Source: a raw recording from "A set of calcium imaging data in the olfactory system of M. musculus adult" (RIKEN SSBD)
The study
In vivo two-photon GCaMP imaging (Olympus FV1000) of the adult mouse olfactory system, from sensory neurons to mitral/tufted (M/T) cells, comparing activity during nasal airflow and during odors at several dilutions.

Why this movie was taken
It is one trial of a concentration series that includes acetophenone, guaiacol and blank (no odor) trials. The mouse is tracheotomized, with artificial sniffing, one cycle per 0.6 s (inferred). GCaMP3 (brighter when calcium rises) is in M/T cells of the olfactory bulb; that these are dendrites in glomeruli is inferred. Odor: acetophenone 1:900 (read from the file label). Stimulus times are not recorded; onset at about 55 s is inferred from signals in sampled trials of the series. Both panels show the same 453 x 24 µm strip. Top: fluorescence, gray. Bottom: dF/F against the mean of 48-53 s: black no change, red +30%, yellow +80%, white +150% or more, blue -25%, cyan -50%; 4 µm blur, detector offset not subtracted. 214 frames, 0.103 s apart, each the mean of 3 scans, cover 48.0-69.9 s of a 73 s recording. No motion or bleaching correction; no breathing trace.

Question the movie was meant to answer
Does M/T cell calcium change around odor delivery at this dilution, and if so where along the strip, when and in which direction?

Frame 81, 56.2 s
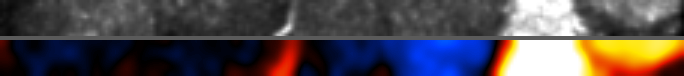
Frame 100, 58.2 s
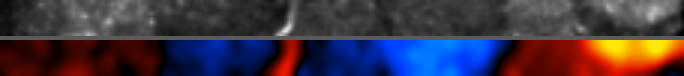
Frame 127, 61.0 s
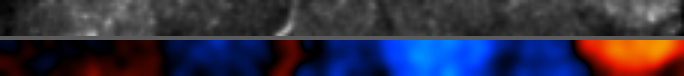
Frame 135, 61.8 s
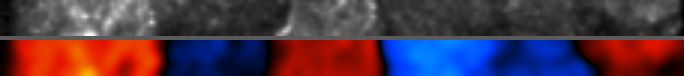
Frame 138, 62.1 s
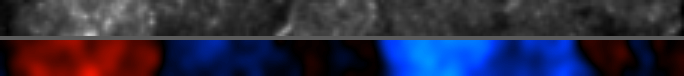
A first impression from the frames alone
One glomerulus loses both calcium level and sniff rhythm, and the loss outlasts odor by many seconds. Seen in frames: the domain that swings most before odor settles about 29% below its mean by 58.2 s and 33-35% below later, almost without pulsing. It stays there after its neighbour's burst ends by about 58.7 s and after the presumed odor end near 61.5 s. The notes report that it keeps its rhythm and averages about 9% low in the blank. Inference: inhibition driven moment to moment by the excited neighbour cannot explain this duration. Slow presynaptic inhibition, odor retained in the mucosa acting as an inverse agonist or antagonist on this receptor, or desensitized airflow sensitivity would fit better.

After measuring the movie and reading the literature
A smell unit flickers on, then goes silent
In both acetophenone trials examined, in one mouse, one smell-processing unit fired for about a third of a second, then fell nearly silent and lost its sniff-by-sniff rhythm, and it had not recovered about eight seconds after the odor apparently ended.

Cause is untested: mitral/tufted calcium alone cannot separate lost sensory input from inhibition, and the files cover one mouse, two acetophenone trials and one blank.

Before odor, this strip of mouse olfactory bulb pulses with each artificial sniff, and the domain just past mid-strip (X) pulses most, at about 0.18 of its mean in 5 of 5 opened trials. With acetophenone 1:900 the linearised gray level falls to -0.42 at 56-58 s and about -0.54 after 62 s; the offset-laden color panel gives roughly one third, as the first reader wrote. The rhythm drops to about 0.01. Nothing returns in the 8 s after other domains' off-responses near 61.7 s. Acetophenone 1:100 gives the same floor, so 2 of 2; the blank and two guaiacol trials do not show this lasting form, 0 of 3. X does not move, and neighbours brighten meanwhile. Averaging three scans cannot remove a 0.6 s rhythm. X is normal before odor in the later opened trials, so it recovers between trials.

Two things change the reading. First, in 2 of 2 acetophenone trials X is briefly excited: an extra peak comes 0.42-0.44 s after the last instead of 0.60 s, about +0.4 to +0.5 above the expected rhythm, confined to X. X has some onset excess in 5 of 5 trials, blank included, so an apparatus effect is not excluded. Second, X is not alone: 11 of 30 domain-trials go silent by one criterion. The 6 deepest all followed excitation, but 3 of the 11 (B twice, C once) had little or none, and B stayed silent past the presumed odor end.

I favor, at 0.40, a sensitive receptor driven past its working range: sensory neurons adapt or stop spiking within a sniff and stay unresponsive, airflow included. Bulbar inhibition is nearly as likely (0.35): B and C speak for it, and the first reader excluded it using one neighbour while another stayed excited to 62 s. Receptor inverse agonism or antagonism (0.20) is weakened by the initial flicker.

The record carries no paper, and the likely source, Iwata et al. 2017, could not be read. The nearest paper opened, PMC8059884, reports M/T suppression together with reduced glutamate input; others report sensitive glomeruli weakening at high dose (PMC11908152) and habituation lasting minutes (PMC4585128). What may be new is narrow: near-complete, lasting loss of an air-driven rhythm after a flicker of excitation, in one domain.

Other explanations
1. Inhibition within the bulb (lateral, GABA-B presynaptic, feedforward): 0.35. For: B and C go quiet with little or no excitation, B in 2 of 2 acetophenone trials and past odor end; X falls as N and E rise; a short window of excitation followed by inhibition is published (PMC12236928). The first reader's duration argument excludes only N: E stays excited to about 62 s, and most glomeruli are outside the strip. Against: X stays at the floor after E falls, while A and C pulse; PMC12236928 reports over 180 ms, not seconds.
2. Receptor-level inverse agonism or antagonism, odor retained in mucus: 0.20. For: would lower tonic and airflow-driven activity together and last; same floor at both doses. Against: excitation first in 2 of 2 (unless an onset artefact of air supply), and guaiacol 1:2700 silences the same domain after exciting it.
3. Focus shift, motion, bleaching, spill of light: 0.03. Against: drift at most 0.2 pixel, sharp borders, repetition, rhythm of 0.18-0.19 before odor in 5 of 5 trials.
4. Failed artificial sniffing: 0.01. A and C pulse in the same frames.

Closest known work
NEAREST: PMC8059884 (opened, passages): M/T suppression in mouse glomeruli often comes with glutamate below baseline, attributed to OSN adaptation, receptor inhibition or loss of tufted-cell drive. Same: suppressed ongoing M/T calcium. Left over: near-total loss of the sniff rhythm after a 0.3 s flicker, lasting over 8 s past odor, not seen in the passages read.
PMC11908152 (opened, passages): M/T glomeruli that rise then fall with concentration, typical of sensitive ones; explained by bulbar inhibition. Differs: concerns dose.
PMC12236928 (opened, passages): short excitable window then inhibition; differs in duration.
PMC4585128 (opened, passages): 30 s odor depresses later odor responses for minutes through peripheral adaptation; resting rhythm not tested in passages read.
PMC7335155 (opened, passages): OSN antagonism and inhibitory responses; supports rival 2.
PMC13116878 (opened, passages): glomerulus-specific basal activity partly driven by airflow.
PMC6597857 (opened, passages): inhalation-linked M/T suppression.
PMC4219419, PMC3610170, PMC8085013 (opened, passages): background, no matching event seen.
Not available: PMC6474342, PMC3761593. From memory the latter is the post-odor 'afterimage' paper, a lead only; it could already contain this.

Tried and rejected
Focus loss, motion, bleaching. Duplicates, saturation. Global sniff failure. Glow from N or E as source of X's early peak: it fills X and X falls while N still rises. 'Only one glomerulus': rejected, 5 of 6 domains go silent at some time in the main movie. 'Silence always follows excitation', my own idea: narrowed to the 6 deepest cases, since 3 of 11 lack clear excitation. A common onset effect of the apparatus: not rejected, since X exceeds its test range in 5 of 5 trials, though by little in guaiacol 1:8100.
PROCESSING: averaging 3 scans (0.103 s) smooths equally before and after odor and cannot abolish a 0.6 s rhythm. The strip is a single scanned field (no projection is described), but a 24 µm cut misses most glomeruli. The excerpt ends at 69.9 s of 73 s, so recovery is unseen. Color scale and offset change the percentage, not the loss of rhythm. Windows and criteria were chosen after seeing the traces.

